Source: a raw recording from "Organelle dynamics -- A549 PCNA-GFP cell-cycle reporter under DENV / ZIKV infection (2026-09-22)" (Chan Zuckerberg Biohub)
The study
Live A549 human lung adenocarcinoma cells, endogenously tagged with PCNA-GFP, were left uninfected or infected with Dengue or Zika virus at MOI 5 (70,000 cells seeded per well) and imaged in 3D on a correlative label-free and light-sheet microscope. The collection pairs a cell-cycle reporter with label-free images; 28 fields were filmed per condition.

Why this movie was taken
It is one Dengue field from well C3, not chosen for what it shows, and it may be uneventful. Left: PCNA fluorescence (white), a reporter of DNA replication foci in S phase. Right: label-free phase of the same field, one plane. No channel reports which cells are infected. 91 frames, 30 min apart, 3 to 48 h after infection, so infection precedes the first frame; 0.227 µm per pixel. Fluorescence is a projection that may not span the cells' whole depth, shown at fixed contrast with gamma 0.55; the brightest parts can saturate. Bleaching, drift and focus are uncorrected. Fields of one well may overlap, so they are not independent replicates.

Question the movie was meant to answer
Do PCNA signal and pattern, cell division, cell shape and cell survival change over 3 to 48 h after Dengue virus is added, and if so when and in which cells?

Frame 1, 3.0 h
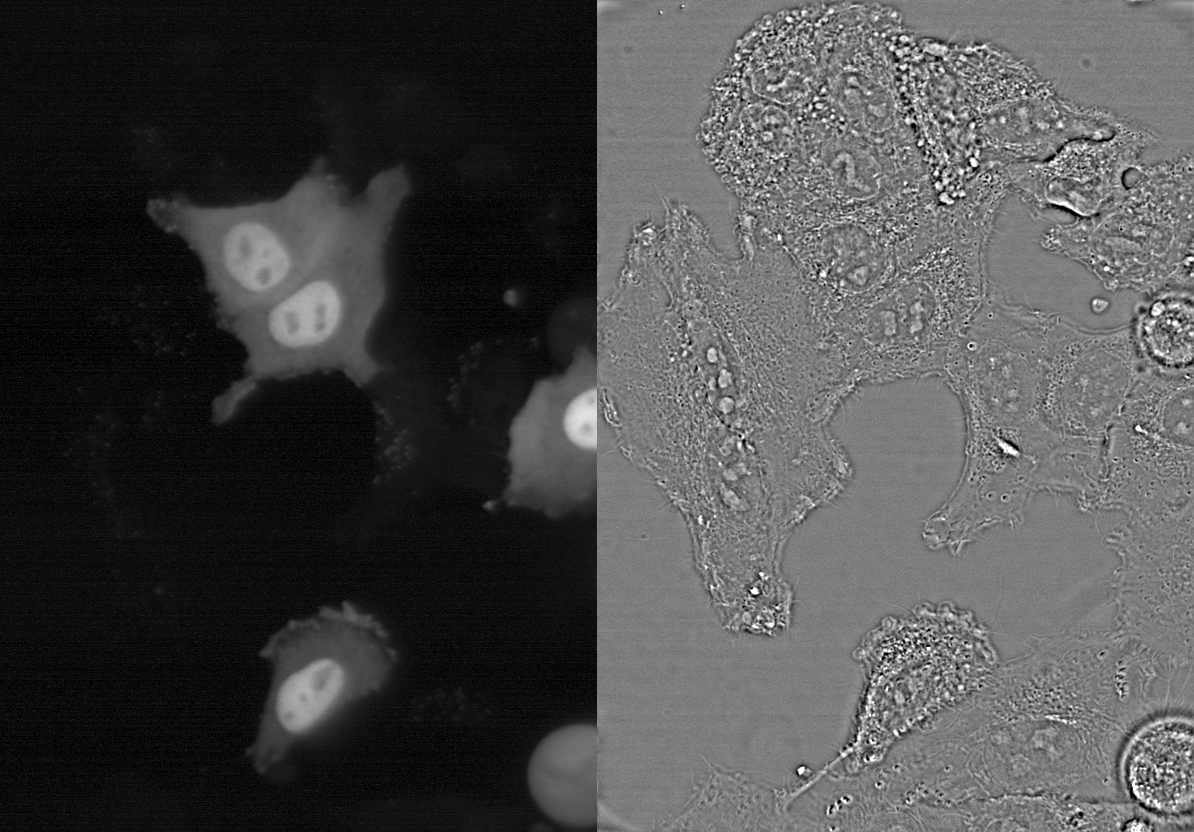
These are A549 lung carcinoma cells, a flat, motile epithelial line that Dengue virus can infect. PCNA is the sliding clamp that tethers DNA polymerase to its template. In S phase it gathers into replication foci, in G1 and G2 it spreads through the nucleoplasm, and at mitosis it floods the cell once the nuclear envelope breaks down. Dengue copies its RNA on cytoplasmic ER membranes, so any change in PCNA would be an indirect effect on the host cycle or on survival.

At 3 h the culture looks healthy and mostly spread. Only a minority of cells carry clear PCNA-GFP; the others show at most faint puncta, probably autofluorescent lysosomes, so their cycle must be judged from phase alone. The neighbouring pair of labelled nuclei, and the nucleus of the lone cell below, hold smooth PCNA that spares the nucleoli, without resolved foci, which fits G1 or G2. The pair may be sister cells or one binucleate cell. The lone cell has a ruffled front and a thin tail, as a crawling cell does. The round cell near the lower edge has PCNA throughout and no nuclear outline, so it is probably mitotic, though a dying cell could look similar. Nothing yet identifies infection.

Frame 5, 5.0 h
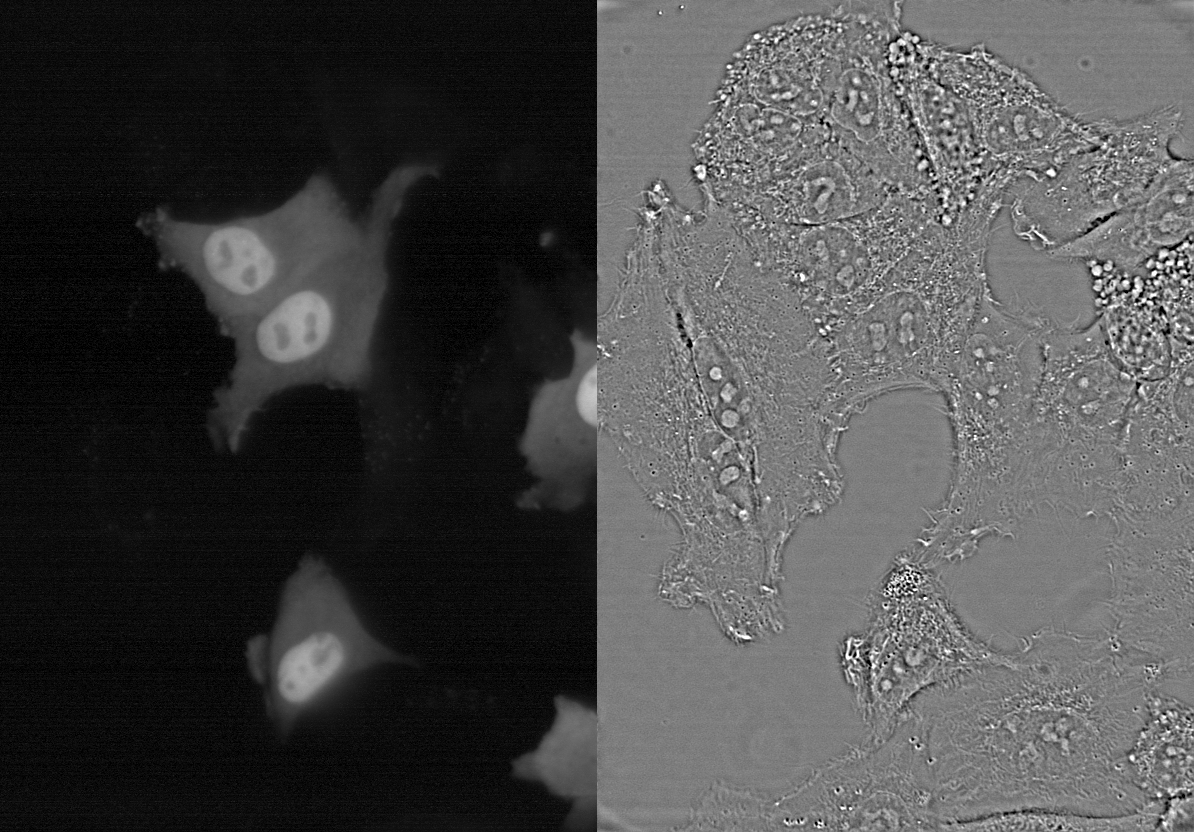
The culture is still growing and moving at 5 h, with no visible death. The round PCNA-filled cell at the lower edge was indeed mitotic: by 3.5 h two rounded bodies sit in its place, and the PCNA-filled cytoplasm there then blebs and flattens onto the substrate, as daughters do when they rebuild adhesions. Their nuclei are cut off by the field edge, so PCNA re-entry cannot be seen. The unlabelled round cell higher on that edge also flattens and shows a nucleus by 4.5 h, possibly after division, though no sister is visible.

The lone cell repolarises, losing its broad ruffled front, stretching its tail until 4 h, then retracting it as a new pointed front and a side ruffle form, probably through shifting actin assembly and adhesion. Its nucleus and the paired nuclei keep smooth PCNA, so none has visibly entered S phase. Dengue has probably barely begun replicating, and nothing here points to a viral effect.

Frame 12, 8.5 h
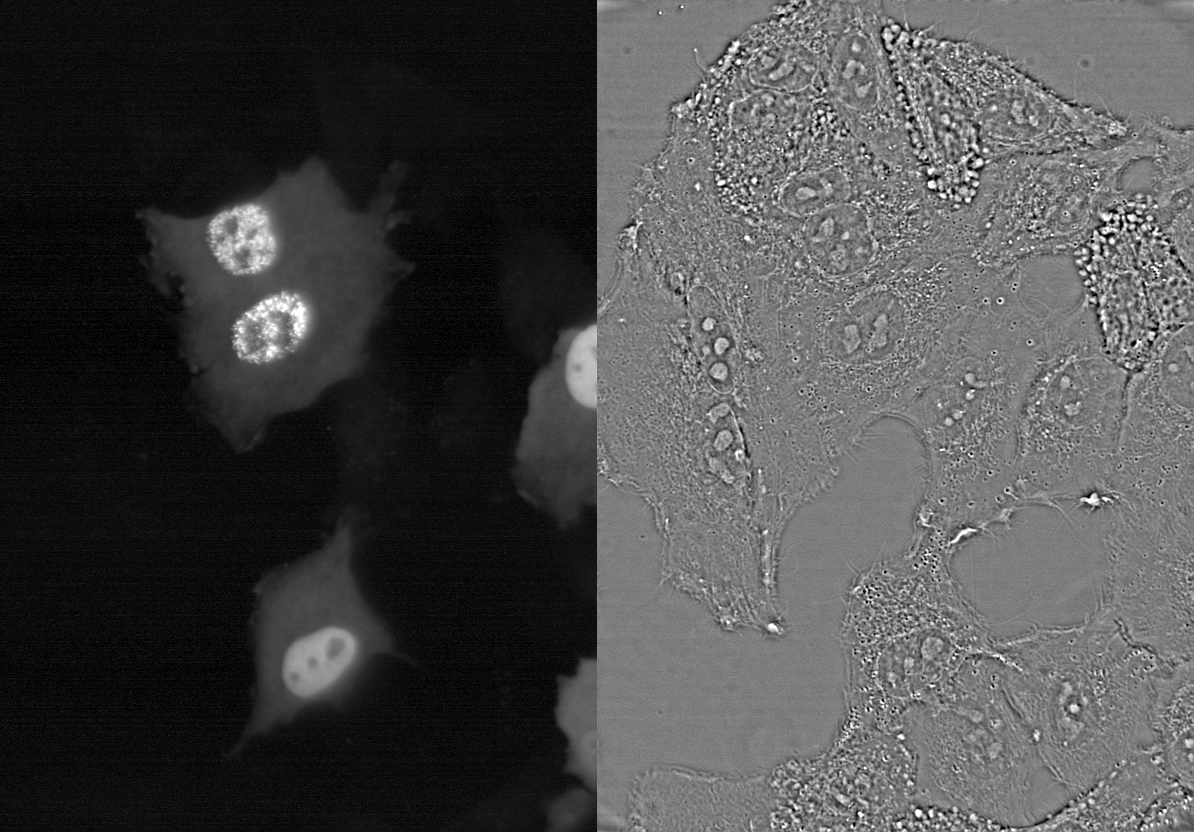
The culture is still cycling: both paired nuclei enter S phase, one after the other. PCNA is smooth in both at 6.0 h. By 7.0 h the upper nucleus is packed with fine foci that spare the nucleoli, while the lower stays smooth until 8.0 h and holds similar foci at 8.5 h. This abrupt switch fits PCNA loading onto DNA as origins fire in early S, and it places the earlier smooth state in G1 rather than G2. The stagger of at least 1 h favours two cells, possibly sisters, over one binucleate cell, whose nuclei usually start S together. The lone cell and the labelled cell at the side edge keep smooth PCNA.

Beside the lone cell, an unlabelled cell rounds up by 6.0 h and two flat cells with nuclei occupy its place by 7.0 h, so it divided. Another rounds at the lower edge at 7.5 h and has flattened by 8.0 h, probably after mitosis, with daughters unresolved. No cell visibly dies, and infection in these cells remains unknown.

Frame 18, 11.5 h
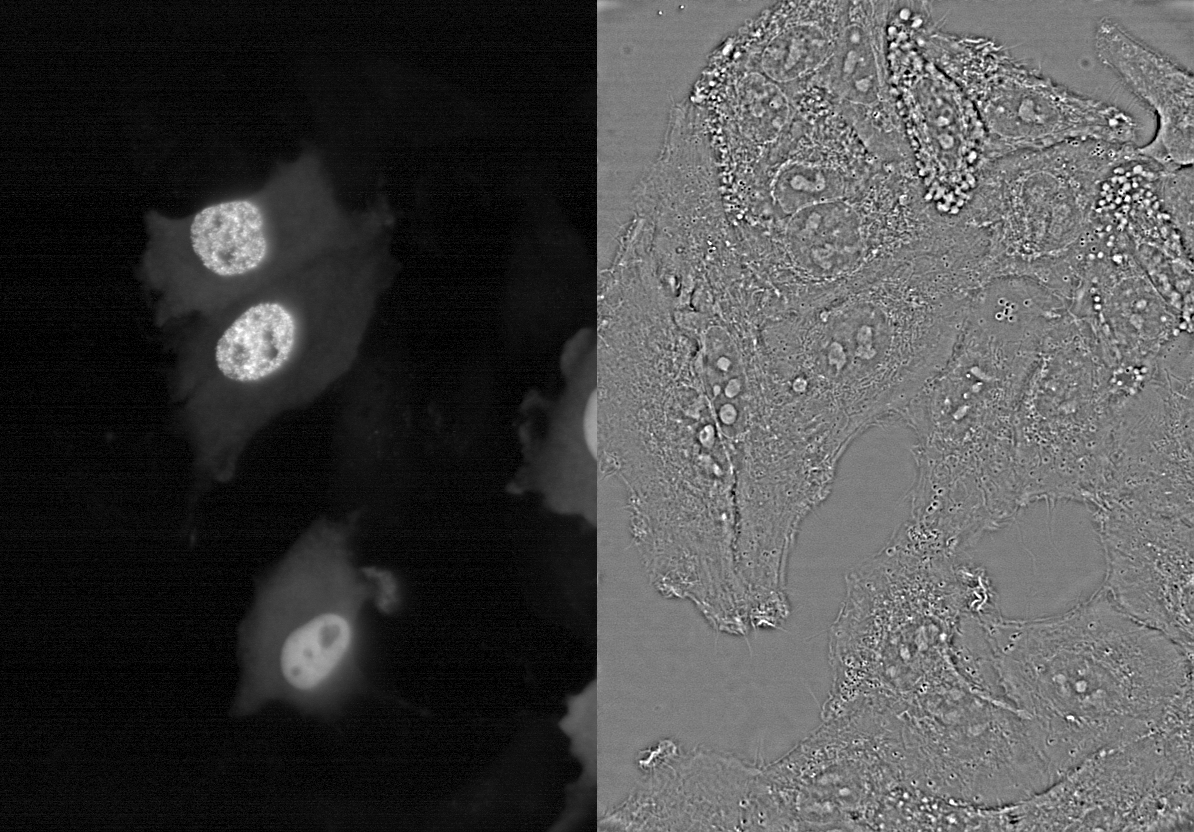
Both paired nuclei are now well into S phase. Each keeps PCNA in foci at every time point, at least 4.5 h after the upper nucleus switched and 3 h after the lower. The lower nucleus's foci begin strong and clustered toward one side, then spread more evenly, while the upper's become less contrasted. This probably reflects clamps unloading at finished replicons and reloading where new origins fire, though focus or bleaching could also soften the foci. Both nuclei enlarge slightly, as expected while chromatin is duplicated. Neither shows the few large foci typical of late S in other cells. From about 10.5 h, a thin PCNA-poor seam separates their cytoplasms, strengthening the case for two cells.

The lone cell stays smooth, so it has not entered S phase. It shortens its tail by 11.5 h and extends a side ruffle from 11.0 h, probably repolarising again. Unlabelled neighbours shift and spread, with no clear division or death. Nothing here suggests that replication or motility has been blocked, but infection in these cells remains unknown.

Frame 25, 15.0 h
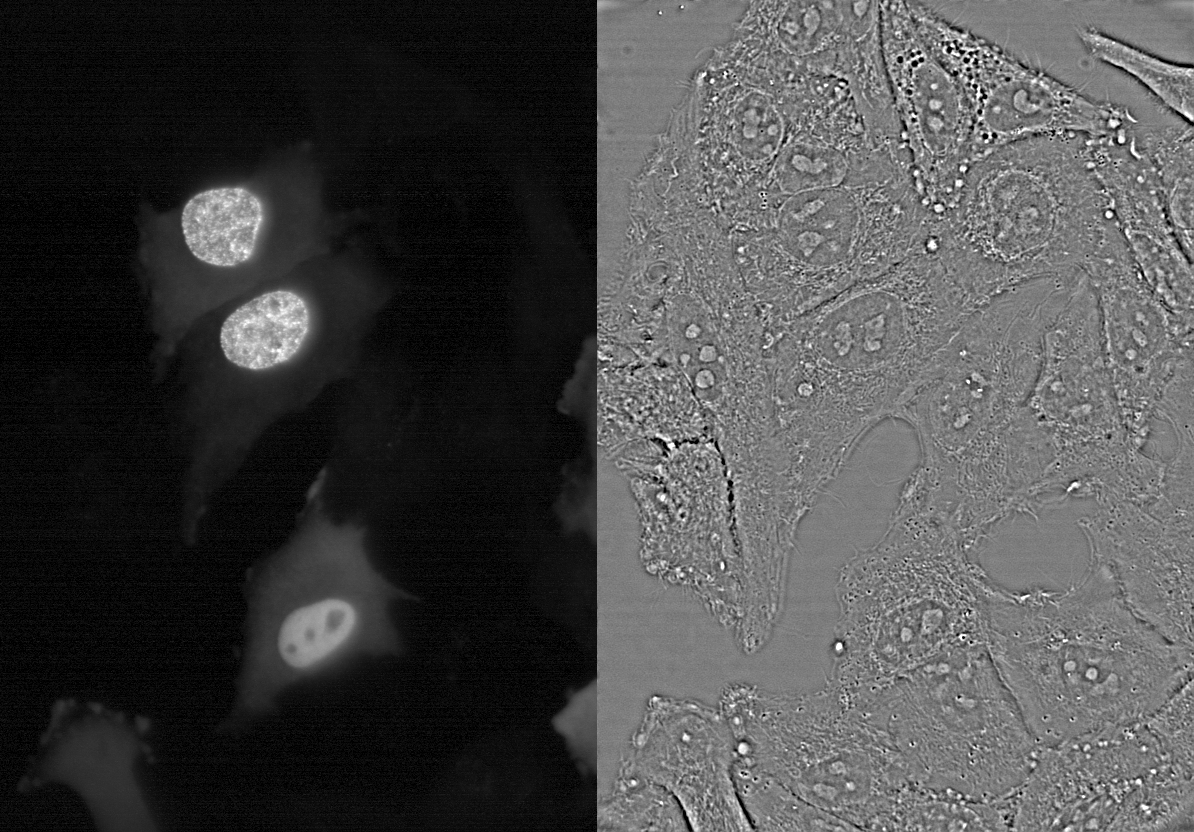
The culture keeps replicating and dividing. Both paired nuclei remain in S phase, about 8 h after the upper one entered and 6.5 h after the lower, and both have enlarged further, to about 220 and 270 µm². Their PCNA becomes a finer, more even mesh, and by 14.0–15.0 h the upper nucleus also carries brighter foci along one rim. By 15.0 h the lower has a few at its edge too. In other cells, replication moves to the nuclear periphery in mid S (PMC3447815), so both are probably advancing rather than stalled.

At the field edge beside the pair, an unlabelled cell has rounded by 14.5 h, held by retraction fibres and with a bar inside that is probably the metaphase plate. By 15.0 h two flattening cells replace it: mitosis completed. A labelled cell at the lower edge probably divides too. At 14.5 h part of a rounded, PCNA-containing body sits there on retraction fibres, and by 15.0 h a blebbing, PCNA-filled process spreads in, as daughters do after mitosis; its nucleus and any sister are out of view.

The lone cell keeps smooth PCNA while remodelling its protrusions. Upper cells' granules turn from bright to dark, probably from focus rather than vacuolation. No death or clear viral effect is visible.

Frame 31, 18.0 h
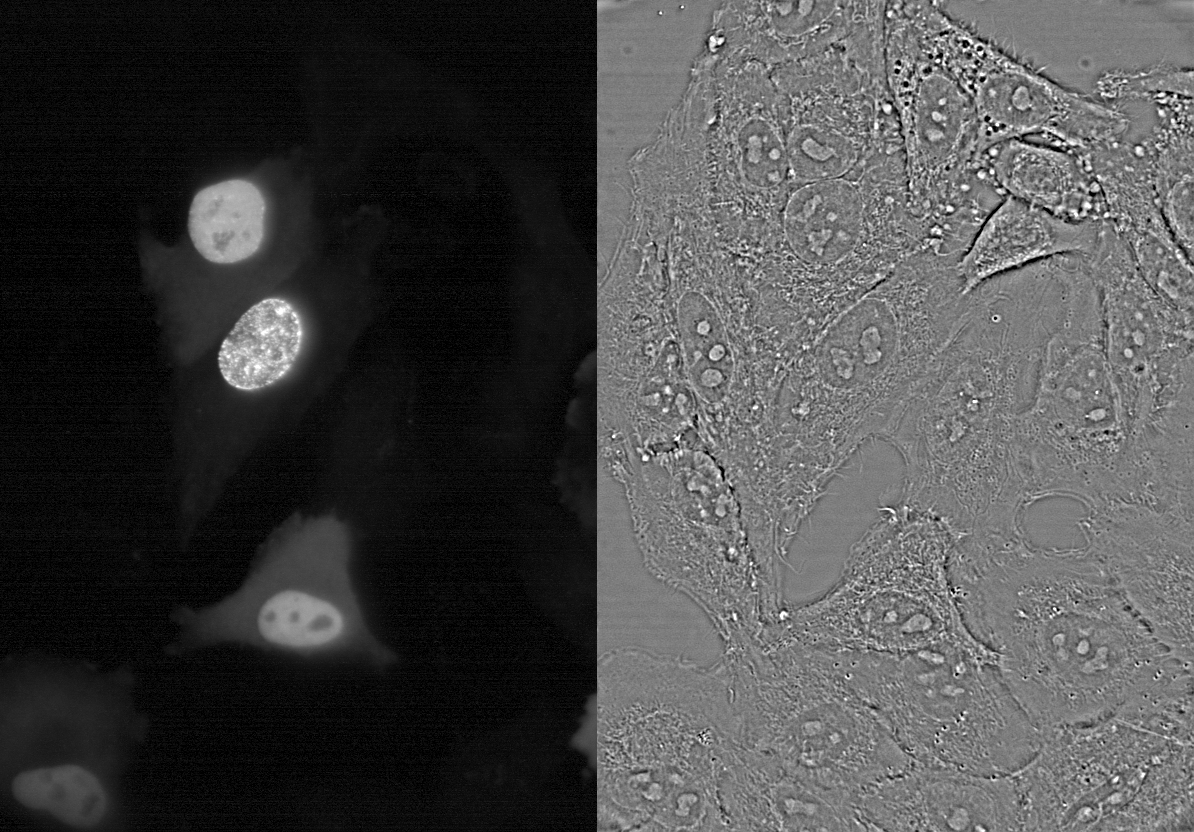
The upper cell of the pair finishes DNA replication and enters G2. Its nucleus keeps PCNA foci until 16.5 h, loses them by 17.0 h and stays smooth around dark nucleoli to 18.0 h, as expected when clamps unload from finished forks. Focus loss is unlikely, because the lower nucleus stays sharply punctate beside it. S phase thus lasted about 10 h, with no sign of a block. It is shorter than the 11.5–16 h seen in ten cells of three uninfected fields from this experiment, and it ends without the strongly contrasted foci those cells show last. Faster replication or an early exit could explain this, although nuclear PCNA did rise about 1.6-fold. The lower cell is still replicating; its foci grow brighter and line the nuclear rim, which fits mid-to-late S.

Below the granular upper cells, an unlabelled cell contracts at 17.0 h, is round on retraction fibres at 17.5 h and is replaced by two compact daughters at 18.0 h, so mitosis remains quick.

The lone cell keeps smooth PCNA while pushing out a side process. Over 15 h its nuclear PCNA has not risen and its nucleus has barely grown, staying near 200 µm², so a prolonged G1 is likelier than G2. The lower-edge cell brings its smooth nucleus into view from 16.0 h. No death is visible.

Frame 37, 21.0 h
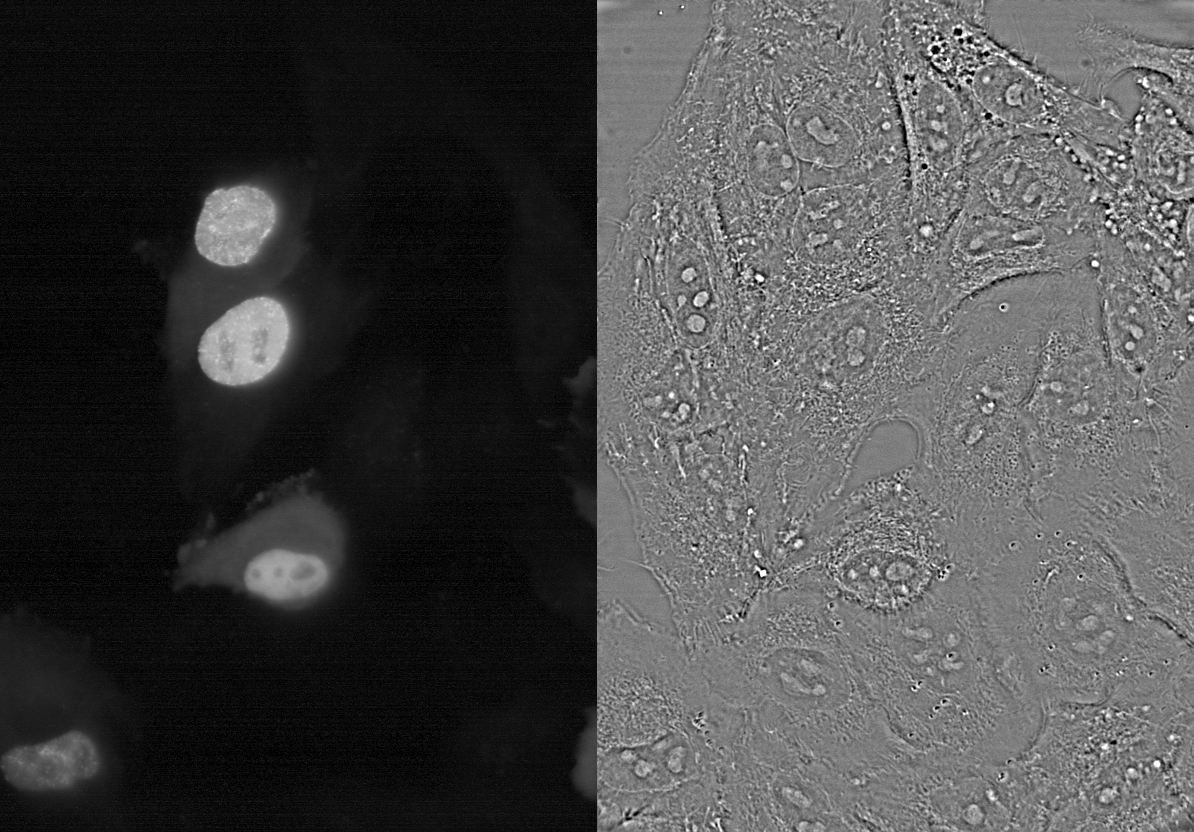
The lower cell of the pair now finishes its DNA replication. Its PCNA foci are strong until 19.0 h, thin sharply by 19.5 h and are mostly gone by 20.0 h, leaving smooth nucleoplasm with a few rim specks, probably the last forks in late heterochromatin. Its S phase thus lasted about 11–12 h, during which its nuclear PCNA roughly doubled.

The upper nucleus, smooth until 20.0 h, turns mottled from 20.5 h and its nucleoli become less distinct by 21.0 h. About 3.5–4 h into G2, this could be chromatin beginning to condense and exclude PCNA before mitosis, or an early sign of stress. Focus is an unlikely cause, since its sister stays smooth beside it. The lower-edge nucleus, smooth until 20.5 h, carries fine foci at 21.0 h that spare its nucleoli, perhaps entering S about 6.5 h after its probable mitosis, but one frame cannot settle it.

The compact daughters below the granular cells have flattened around clear nuclei. An edge cell rounds at 19.0 h, is two bodies by 19.5 h and two flattening cells by 20.0 h, so it divided. The lone cell retracts its processes and is compact by 21.0 h, trailing PCNA-containing fragments on its withdrawn side; its nucleus remains free of foci. No death is visible.

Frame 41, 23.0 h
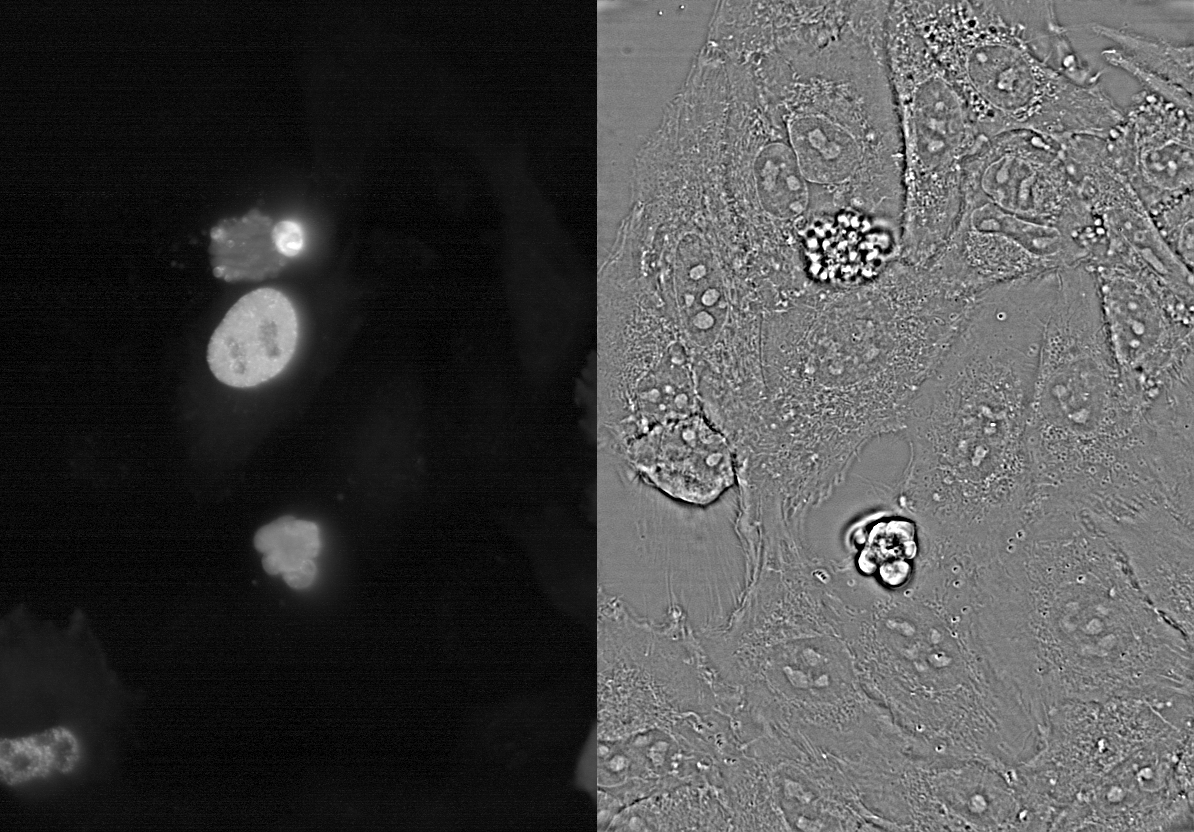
Two labelled cells die within the same half hour, the first clear deaths in this field. At 21.5 h the upper cell of the pair and the lone cell both collapse into blebbing bodies with shrunken, lobed nuclei, which looks like apoptosis, where caspases drive actomyosin contraction. The upper nucleus then condenses into an intense PCNA ball with fragments by 22.0 h. The lone cell instead loses its nuclear boundary as PCNA spreads through the body, and a few large blebs remain by 23.0 h. No daughters form, arguing against mitosis.

The upper nucleus's mottling and the lone cell's retraction were probably preludes to death. One cell had finished S phase; the other never visibly entered it. Dengue-induced apoptosis is plausible, but light damage to labelled cells is also possible.

The surviving sister stays mostly smooth, consistent with G2. The lower-edge nucleus, by contrast, is now full of PCNA foci: they strengthen from 21.5 to 23.0 h and spare the nucleoli, much as the pair's did at S entry. It has probably begun replicating, although foci at damaged or stressed chromatin cannot be excluded. An unlabelled edge cell contracts with nucleoli intact; its fate is open.

